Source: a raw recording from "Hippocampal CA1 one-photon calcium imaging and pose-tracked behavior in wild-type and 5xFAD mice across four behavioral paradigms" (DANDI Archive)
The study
A collection of one-photon miniscope recordings from hippocampal CA1 of freely moving wild-type and 5xFAD (Alzheimer's model) mice in open fields and a contextual fear task, some given saline or the NMDA-receptor blocker MK-801. It was collected to ask how CA1 cells represent place, movement, objects and context.

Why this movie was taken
It is one memory test of many. The wild-type male, 12 months old, explored the chamber, returned 7 days later for a footshock followed by MK-801 (0.3 mg/kg), and was re-exposed after another 7 days, with no shock or injection. Dorsal CA1 expresses GCaMP6s (brighter when calcium rises), seen through a GRIN lens. Left: fluorescence. Right: local dF/F above each pixel's 30th percentile, diffuse background subtracted (black 0, white +44.1%), so field-wide changes show only on the left. Pixels 2.5 µm; 178 frames, each averaging 10 raw frames (about 0.34 s), over 59.43 s starting 41 s into the session. Rigid motion correction; no bleaching correction. The animal is not shown; scored freezing: 2.7-3.9, 5.8-8.4, 9.6-11.1, 11.7-12.7, 13.4-15.8, 24.1-25.7, 28.2-29.3, 30.2-31.7, 32.9-34.3, 36.3-37.5, 39.4-41.0, 51.4-53.0, 53.7-57.1, 59.1-59.4 s.

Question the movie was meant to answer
Which CA1 cells are active, and when, during re-exposure, and does activity relate to freezing or movement?

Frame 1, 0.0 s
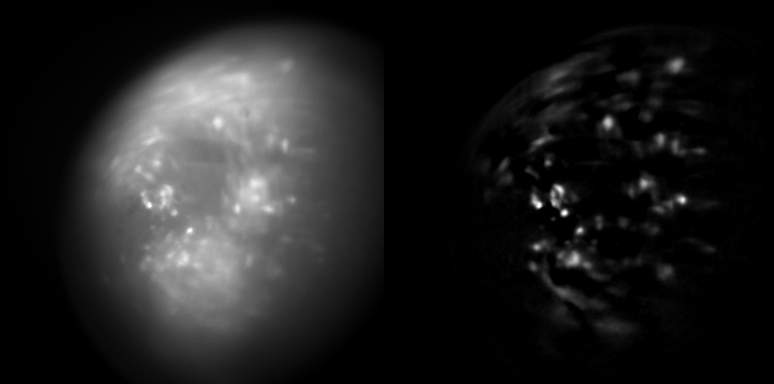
Dorsal CA1 pyramidal neurons are packed in a thin layer beneath the lens. Excitatory input from CA3 and entorhinal cortex, gated by local interneurons, makes each cell fire sparsely, often only at certain places or in certain contexts. Bursts of spikes open voltage-gated calcium channels, and calcium binding brightens GCaMP6s within a few hundred milliseconds. The signal then takes a second or more to fade, so each flash reports recent firing rather than single spikes. The CAG promoter used here is not neuron-specific, and in other work it also labelled presumptive astrocytes (PMC8426581), so pyramidal identity is likely but not shown. The test asks which cells fire when the mouse re-enters a chamber where it was shocked and then given MK-801, and whether they fire with freezing or movement. NMDA-receptor block after the shock may have weakened consolidation of that memory, but this recording alone cannot show that.

The mouse is not freezing yet; its first scored bout starts at 2.7 s. A scattered minority of cells already stands above baseline as soma-sized spots, including a tight group beside the dark central patch, probably several neighbouring neurons. Most of the field stays dark in dF/F, consistent with sparse firing. The diffuse glow is probably out-of-focus neuropil and deeper cells, and the curved streaks near the lens edge are probably processes or residual tissue motion. One frame cannot show whether the bright cells are rising or decaying.

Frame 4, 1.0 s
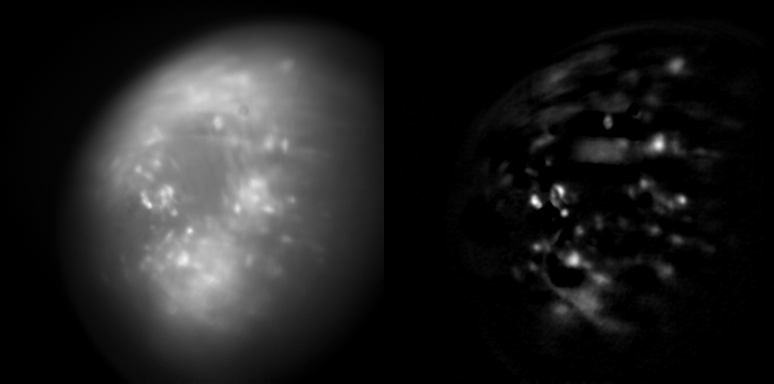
One CA1 neuron beside the dark central patch is probably firing a burst while the mouse is not scored as freezing. Its soma brightens steadily over about a second, and its raw fluorescence above the surrounding tissue more than doubles, the stepwise climb expected as successive spikes add calcium faster than GCaMP6s releases it. A fainter cell farther down that side also emerges. The clear rises are cell by cell, so inputs and local inhibition seem to be selecting individual neurons rather than driving the layer together.

The straight-edged band that brightens within one frame inside the dark patch is too large and uniform for a neuron. It is more likely a shadow lifting or a change of focus. Over the same frames the tight group, a small cell below it and the neuron above the patch all dim while the image loses sharpness, so these losses are probably at least partly optical rather than calcium clearance. The broad glow changes below may share that cause. One second cannot tie any cell to movement.

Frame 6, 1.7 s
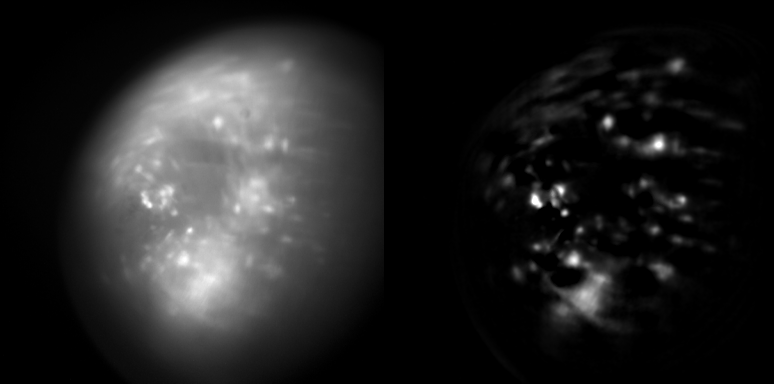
A broad patch of CA1 in the lower field is gaining calcium signal, probably because neuropil or several pyramidal cells below focus are active together. Its glow climbs over successive frames in both fluorescence and dF/F, a pace that fits GCaMP6s, and has no single soma outline. One edge follows a thin curved line, possibly a vessel shadowing the tissue, so a slow change in focus or blood flow remains an alternative.

The band in the dark patch is gone within one frame, too fast for GCaMP6s decay, which supports an artefact. Since the lower glow keeps rising afterwards, the earlier suggestion that they share a cause looks less likely. As the band vanishes, the neuron above the patch only returns to the brightness it had before the band appeared, and most of the tight group does no more than regain its starting level, so neither needs a new burst; both were probably masked. The burst neuron beside the patch goes on to its peak, well above where it started. Freezing has not yet begun.

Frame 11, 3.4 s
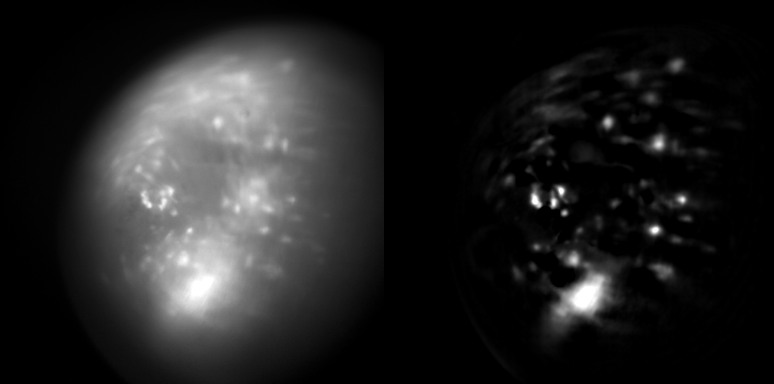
The deep or out-of-focus source in lower CA1 keeps gaining calcium, now beside a newly active single neuron. Its glow climbs in every frame until its centre reaches the top of the dF/F scale, and it becomes more compact as the curved line along its edge fades. Sustained firing of one or a few cells below focus, with their dendrites, now seems likelier than a vessel effect, though slow focus drift is not excluded.

Lower on the far side of the dark patch, a soma-sized cell brightens from about 2.0 s and then holds, probably after a burst. The burst neuron above it dims slightly, as expected if its firing has eased and calcium is being cleared. Part of the tight group also strengthens.

Freezing begins at 2.7 s, but both rises were already under way, and GCaMP6s lags spiking, so freezing onset did not start them. They could accompany slowing beforehand or be unrelated; one bout cannot tell.

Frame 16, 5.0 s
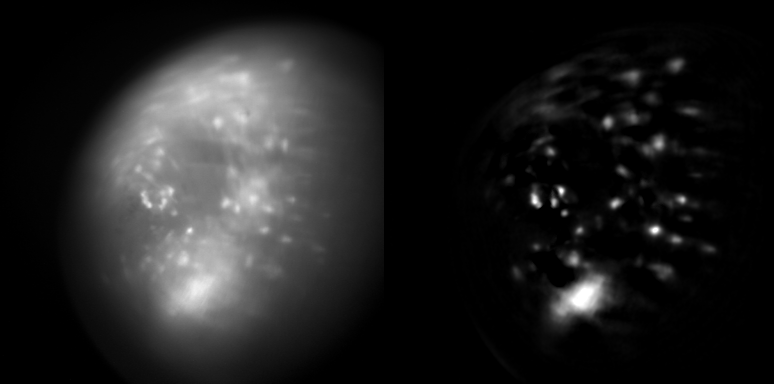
CA1 activity is passing to other cells as the lower source stops gaining calcium and begins to lose it. Its raw glow fades step by step and its halo retreats, although the core still saturates dF/F. That gradual fall fits calcium clearance after firing eases, and strengthens the case for a neuronal source, though focus drift could still contribute.

Meanwhile, a neuron at the edge of the dark patch facing the burst cells brightens from about 3.7 s and plateaus near 4.4 s, probably after a short burst. A cell above the tight group and another near the upper bright neurons also emerge by about 4.0 to 4.4 s. Another spot appears above the edge neuron only at 5.0 s, too recent to call. The brightest cell beyond the patch holds, so it is probably still firing.

Freezing ends at 3.9 s, but the edge neuron was already rising, so renewed movement did not start it. The mixed rises and falls show no common switch at freezing offset.

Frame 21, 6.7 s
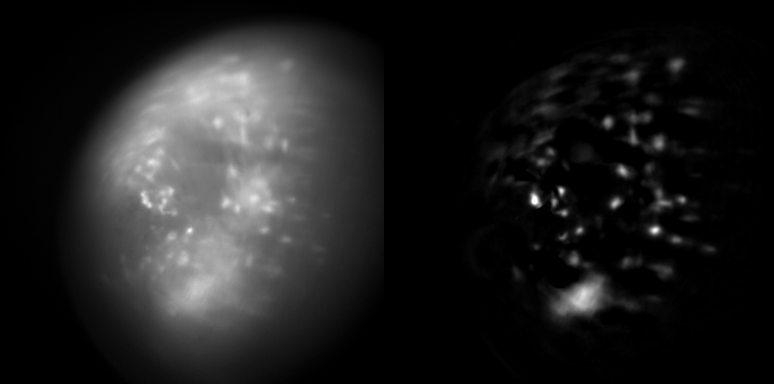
A second neuron at the edge of the dark central patch has fired: the spot first seen at 5.0 s brightens sharply by 5.4 s, then holds and slightly dims, as expected of a short burst followed by slow GCaMP6s decay. The lower source keeps losing calcium, and its core no longer saturates dF/F. The steady decline supports clearance after firing, though focus drift remains possible.

From about 5.4 to 5.7 s, a small irregular patch joins the active cells beyond the edge neurons and is clear by 6.0 s, and an elongated streak appears higher up by 6.4 s. These could be neighbouring somata with dendrites. However, a faint smooth disc returns inside the dark patch at 5.4 s and stays, so a change of focus as the animal's movement changes may add to these signals and to new streaks around the tight group.

Freezing resumes at 5.8 s. The edge neuron rose earlier and the irregular patch started just before onset, so freezing did not trigger them; the streak follows onset, but a single coincidence cannot link them. The brightest cells persist across onset, so CA1 is not broadly silenced.

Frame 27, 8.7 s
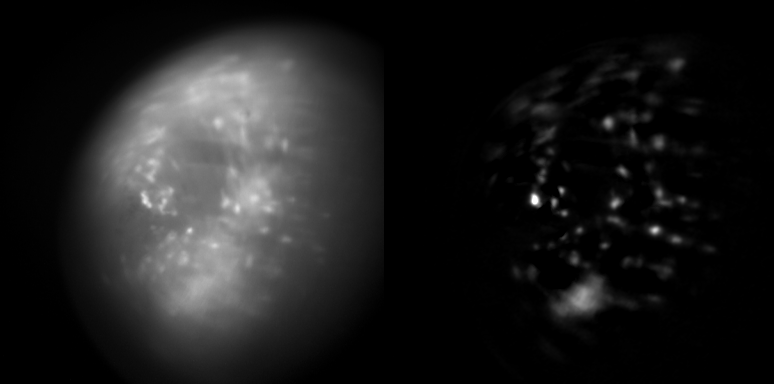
While the mouse freezes, CA1 mostly clears calcium from earlier bursts, but a few other cells become active. Both neurons at the edge of the dark patch dim over successive frames, the upper one more, and the lower source keeps fading. These gradual declines fit GCaMP6s decay after firing stops.

Against that trend, a short row of small spots appears above the tight group's brightest cell from about 7.1 to 7.4 s and persists, and the core of that cell strengthens at about the same time, probably through renewed firing. An elongated spot below the lower edge neuron rises from about 8.1 s, peaks at 8.4 s and then eases; it could be a soma with a dendrite. Fainter cells also emerge farther down. A slight focus shift could contribute to the row.

These rises begin more than a second into the bout, so CA1 can recruit cells during immobility, but one bout cannot show that freezing drives them. Freezing ends at 8.4 s, with no common switch across the cells yet.

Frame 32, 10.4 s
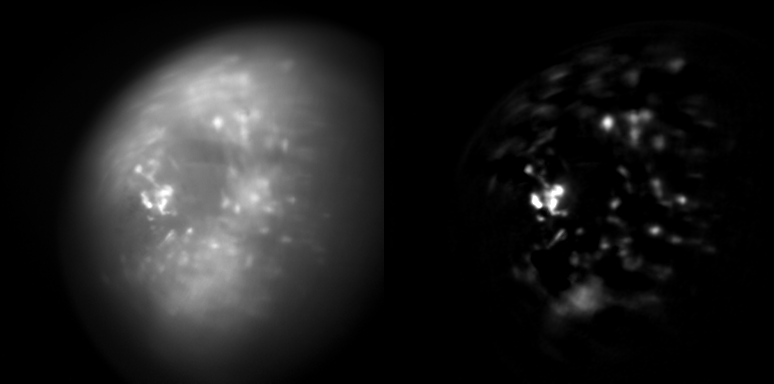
CA1 activates together across several sites, the most synchronous moment so far. Between about 9.4 and 10.4 s, eleven separate bright spots gain calcium: the inner and outer parts of the tight group, a spot below it and one at its branch tip, the neuron above the dark patch, three sources in the cluster beside that neuron, and a soma across the patch. Shared excitation is likely; in other work CA1 neurons fire in brief synchronous ensembles during both immobility and locomotion (PMC12517686). The image also sharpens, so a focus change may add to weak spots.

The tight group has its own strongest burst so far. Thin segments beside its already bright cell emerge at about 9.1 to 9.4 s, then the inner part surges, saturating dF/F and brightening clearly in raw fluorescence. A fine branch joins it to a small spot above, so the "row of small spots" noted earlier was probably at least partly a process. Some of the group may be one neuron's soma and dendrites, lit by back-propagating spikes or dendritic calcium entry. The lower source keeps fading.

Freezing begins at 9.6 s, after the surge's first signs, so onset is an unlikely trigger of those; the wider rise comes within half a second of it, which could reflect common input or coincidence.

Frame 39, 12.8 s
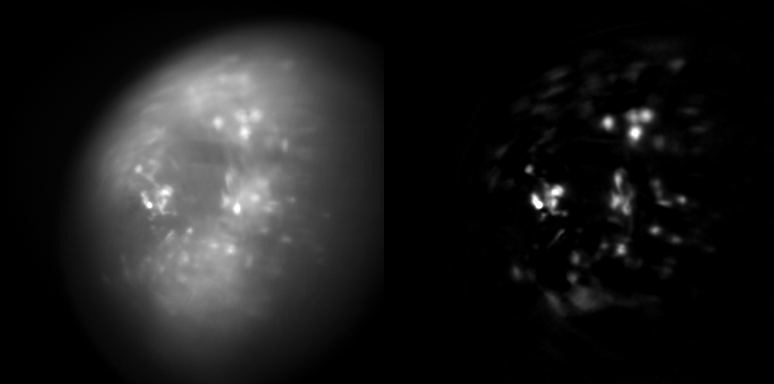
CA1 activity moves from the tight group to neurons above and across the dark patch. In the upper cluster, one soma climbs from 10.4 s to dF/F saturation by about 11.4 to 12.1 s, then holds, as expected of a burst or sustained firing. Two neighbours also strengthen, more modestly, so shared input is possible. The tight group's inner part dims stepwise after its surge, consistent with calcium clearance, while one outer part stays bright. The lower source keeps fading.

Between 11.8 and 12.1 s, thin, looping segments appear along the edge of the patch and keep strengthening, joined in the same frame by a soma-sized cell below. They may be dendrites of active cells. They reach the site of the lower edge neuron, which brightens with them, but their upper end lies just below the upper edge neuron, which stays dim, so that cell is probably separate. Focus shift or overlap remains possible.

The soma's rise spans a freezing bout and the pause after it. The segments emerge within about half a second of the 11.7 s onset, too close to assign cause.

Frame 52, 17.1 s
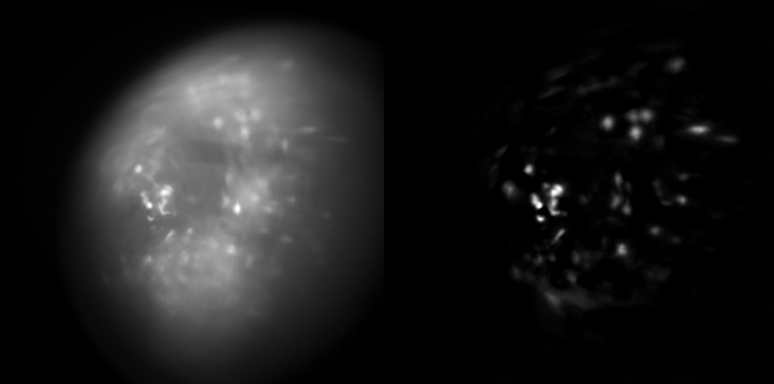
CA1 recruits new cells during this freezing bout (13.4 to 15.8 s) while most earlier ones clear calcium. Near the lens edge, a pair of elongated sources is barely visible at 13.4 s, clear by 14.1 s and strongest around 14.8 to 15.8 s; the nearer one then holds while the one closer to the edge loses about half its signal. They rise in raw fluorescence too, and their later course differs, so these are probably two neurons stretched by off-axis GRIN aberration, although one with a process is possible.

The tight group reactivates piecemeal: a small spot below its outer part and the lower inner segment brighten by 13.8 to 14.1 s, the spot at the branch tip strengthens by about 14.4 s, and the upper inner part climbs again by 15.1 to 15.8 s. This staggering favours several cells or dendritic branches over one uniformly firing neuron. The process below brightens only from about 16.5 s.

The upper cluster and looping segments dim gradually, as expected after firing eases. Several rises start within half a second of freezing onset, but onset timing in one bout cannot show that freezing drove them, and slow GCaMP6s decay could explain why they outlast it.

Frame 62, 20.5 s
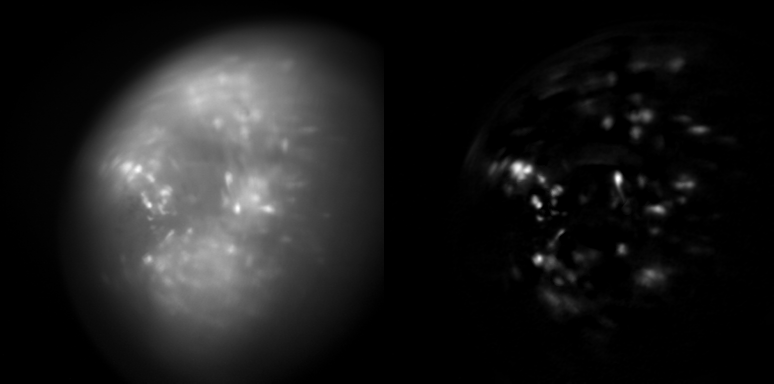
CA1 recruits a fresh set of neurons while the mouse is not scored as freezing, and most earlier cells clear calcium. At the edge of the dark patch, a soma brightens sharply between 18.5 and 19.1 s, then holds, with a tapering process running from it into the looping segments. Its footprint matches the upper end of those segments, which supports a burst reaching the dendrites and suggests that at least some of the segments belong to this neuron.

Beside the tight group's branch tip, one or more new sources emerge by 18.8 s and climb until the cluster approaches dF/F saturation at 20.5 s, brightening in raw fluorescence too. By 19.5 s an elongated cell across the patch, a soma below the tight group and a diffuse, probably out-of-focus lower source have joined. The tight group, upper cluster and lens-edge pair dim.

These rises begin over two seconds after freezing ended at 15.8 s, so the offset itself is an unlikely trigger. Place- or movement-related input is plausible, but position is not shown.

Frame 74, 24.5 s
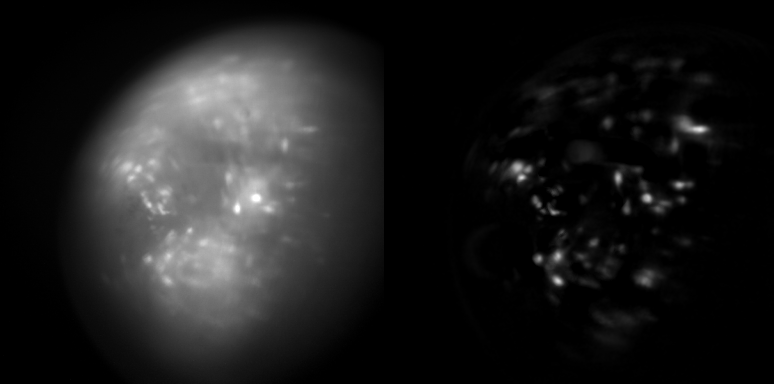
CA1 keeps handing activity from cell to cell in the eight seconds without scored freezing that end at 24.1 s. The branch-tip cluster dims from its peak, consistent with calcium clearance. Across the patch, an elongated source brightens by 21.2 s, peaks around 21.5 to 22.2 s, then fades, as after a brief burst. A teardrop-shaped source at the lower end of the looping segments brightens by 21.8 to 22.5 s, about three seconds after the soma at their upper end; this favours two cells with overlapping processes. A soma below the tight group climbs until about 23.2 s, then holds.

The lens-edge source that was active near 15 s is reused: it climbs again from about 22.8 s, joined by 23.2 s by a compact soma past the edge neurons that becomes very bright in raw fluorescence. Both start before freezing, so its onset did not trigger them, although pre-freezing slowing could contribute. A lower spot and one member of the branch-tip cluster rise from 24.2 s, as freezing begins. They gain raw fluorescence too, so new firing is likely, but a smooth disc too large for a soma, present in the patch from 23.5 s, means a focus shift may add to them.

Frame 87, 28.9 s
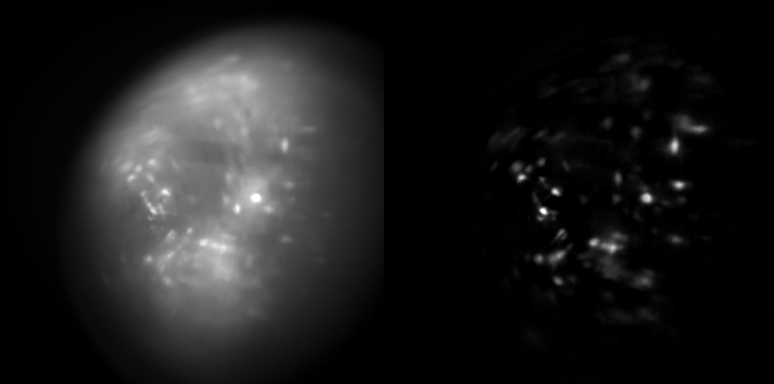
The tight group reactivates one part at a time, which favours separate neurons over one cell and its dendrites. Its inner upper spot emerges at 25.2 s, becomes strong in dF/F by 25.9 s, then dims after 27.5 s. The lower outer spot starts only around 26.9 s and peaks at about 28.2 to 28.5 s. Back-propagating spikes would reach connected dendrites within one frame, although separate dendritic events remain possible.

Beyond the patch, a soma below the fading lens-edge source rises by 25.2 s and then holds. Farther down, the elongated source that burst near 21.8 s fires again, doubling its signal between 25.9 and 26.9 s, so a CA1 cell can be reused within seconds. The looping segments' two main sources lose signal, consistent with calcium clearance. A soma below the patch rises by 25.2 s, and an elongated source joins it by 28.9 s, also in raw fluorescence. The disc becomes a band by 25.9 s, then disappears, supporting an artefact.

These rises fall both inside and outside freezing. The elongated source below the patch follows the 28.2 s onset, but one coincidence cannot link them.

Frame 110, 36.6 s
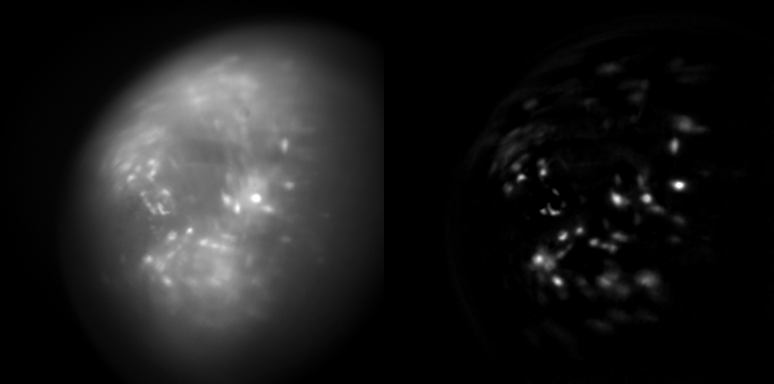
CA1 keeps rotating its active cells through two whole freezing bouts and the start of another. The source beyond the patch that burst near 21.8 and 26.9 s fires a third time: it climbs from 32.6 s, saturates dF/F by about 33.2 to 33.6 s and stays bright. Its rise was under way before freezing began at 32.9 s, so onset did not trigger it. The lower looping segments reactivate between 29.5 and 30.6 s, starting before the 30.2 s onset, and the soma below the patch peaks around 31 s, then clears calcium.

Between 33.2 and 33.9 s, during freezing, two spots below the tight group rise in raw fluorescence as well as dF/F, so several cells probably fired close together. A crescent within the group and lens-edge streaks appear with them, but the crescent's dark hollow suggests a focus shift, so their share in this synchrony is doubtful.

A compact neuron at the patch edge, at or beside the lower edge neuron, surges from 35.3 to 35.9 s, before freezing resumes at 36.3 s, so that onset did not trigger it. A haloed lower source surges only from 36.3 s, also in raw fluorescence, too close to onset to assign cause.

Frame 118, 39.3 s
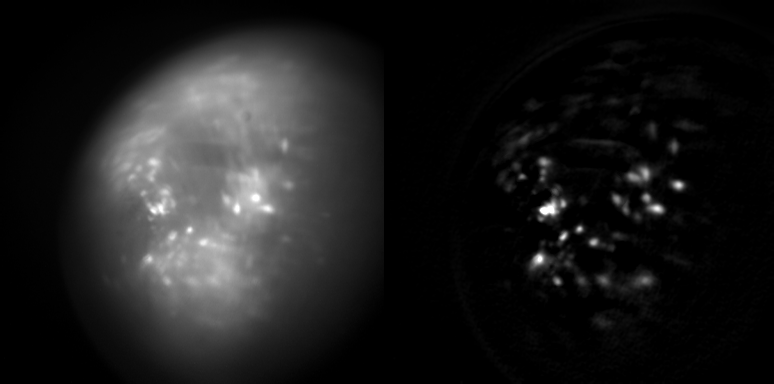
CA1 shifts its activity back to the tight group and to cells across the dark patch, beginning late in the freezing bout that ends at 37.5 s and building through the pause that follows. The tight group's inner side brightens first, from 36.9 s while the mouse still freezes, as a soma below the group fires again. The group's lower part surges between 38.6 and 38.9 s and saturates dF/F by 39.3 s, again piecemeal, as expected of several cells or dendritic branches. Over the same step an elongated source below the bright neurons across the patch rises sharply, and a cluster above them emerges and strengthens.

These rises also appear in raw fluorescence, so calcium entry is likely, and their near-coincidence could reflect shared input. However, a faint disc and then thin lines cross the patch at this time, so a focus shift may add to them.

The haloed lower source peaks around 37.6 to 37.9 s, then dims, and the saturated soma beyond the patch also fades, consistent with calcium clearance. The main surges follow freezing offset by about a second and precede the next onset, so that onset did not trigger them; resumed movement is possible but untested.

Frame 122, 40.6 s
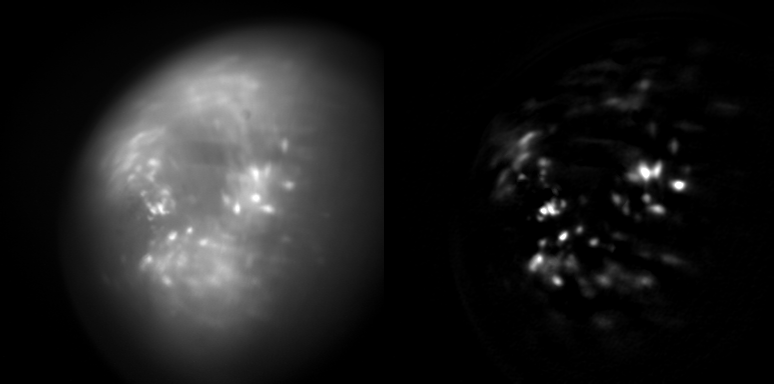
Two or three neighbouring neurons across the dark patch fire in sequence as the mouse enters a new freezing bout (39.4 s). In the cluster that was emerging before the bout, one elongated soma surges between 39.3 and 39.6 s and saturates dF/F; its raw fluorescence peaks at about 40.0 s and is already easing by 40.6 s. The cell beside it climbs more slowly, becoming bright only by 40.3 to 40.6 s and still rising as the first declines, while a third stays weak. This lag favours separate cells with bursts offset in time over one branching neuron. The nearby soma beyond the patch, which had been fading, brightens again, probably through a fourth burst in this minute.

The tight group, the elongated source below the cluster and the core of the haloed lower source all dim, as expected of calcium clearance. Streaks at the lens edge and above the patch strengthen together by 40.0 s as the patch lines fade, so a focus shift may contribute there.

The first cell's surge straddles freezing onset, but its cluster was already rising, so onset is an unlikely trigger; its neighbour's later rise shows only that recruitment continues during immobility.

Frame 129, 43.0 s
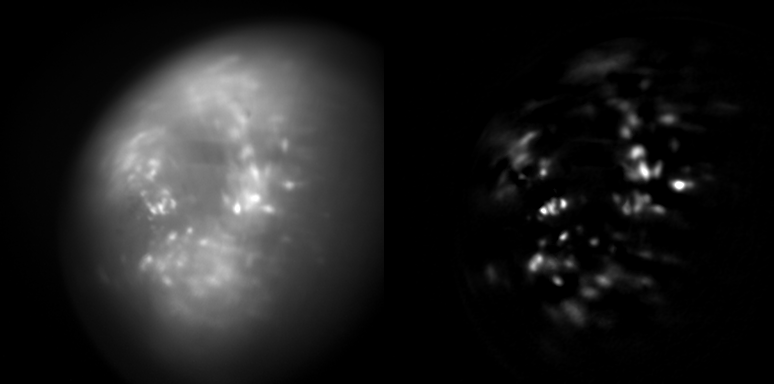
CA1 recruits a chain of neurons along the dark patch's far edge as the mouse stops freezing (41.0 s). Just above the cluster that fired in sequence, a soma emerges faintly at 41.0 s and climbs to strong dF/F by 42.3 to 42.6 s. Others farther up follow from about 41.6 s. Raw fluorescence also rises along this column, so successive bursts are likely, perhaps through shared input.

Below the cluster, finger-like segments near the edge neurons brighten from 41.3 s and then hold, probably as overlapping somata and dendrites. The tight group's inner spot strengthens by 42.3 s while its outer part dims, again favouring separate sources. The cluster's second cell and several somata below the patch lose signal, consistent with calcium clearance.

The main rises follow freezing offset, so movement-related input is plausible, but the first soma's earliest signal coincides with offset and probably reflects spikes at or before it. Diffuse patches near the upper lens edge and lower field appear too, so tissue shift may contribute.

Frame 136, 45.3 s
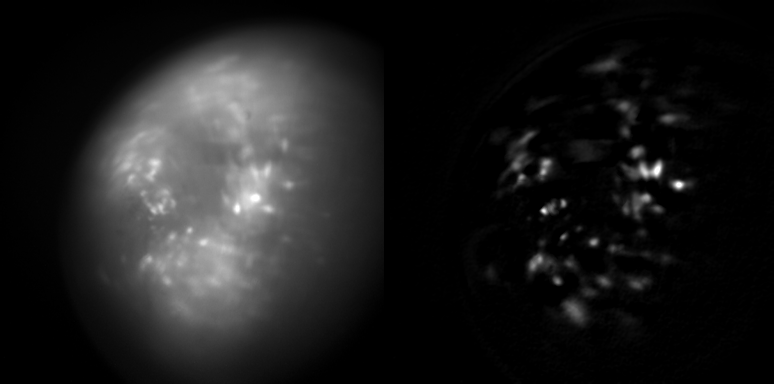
CA1 reactivates one member of the trio across the dark patch while the mouse is not scored as freezing. The trio's second cell, which had been losing calcium, brightens again from 44.3 to 44.7 s and nears dF/F saturation by 45.0 to 45.3 s. Over the same interval its first neighbour loses about a quarter of its signal, which strengthens the case for separate neurons, here with the second firing a new burst.

The soma above them, recruited around freezing offset, fades after about 43.3 s, as expected of calcium clearance after a brief burst. The tight group and a soma below it also dim, while a small soma below the patch climbs to 45.3 s. A member of the branch-tip cluster brightens by about 44.3 s, and a separate spot above the tight group, nearer the patch, strengthens from 44.7 s.

These rises come over two seconds after freezing ended at 41.0 s, so the offset is an unlikely trigger; place- or movement-related input is possible but untested. An oversized smooth disc reappears in the patch at 44.0 s, probably an artefact, so faint streaks emerging below the patch around then may partly reflect a focus shift.

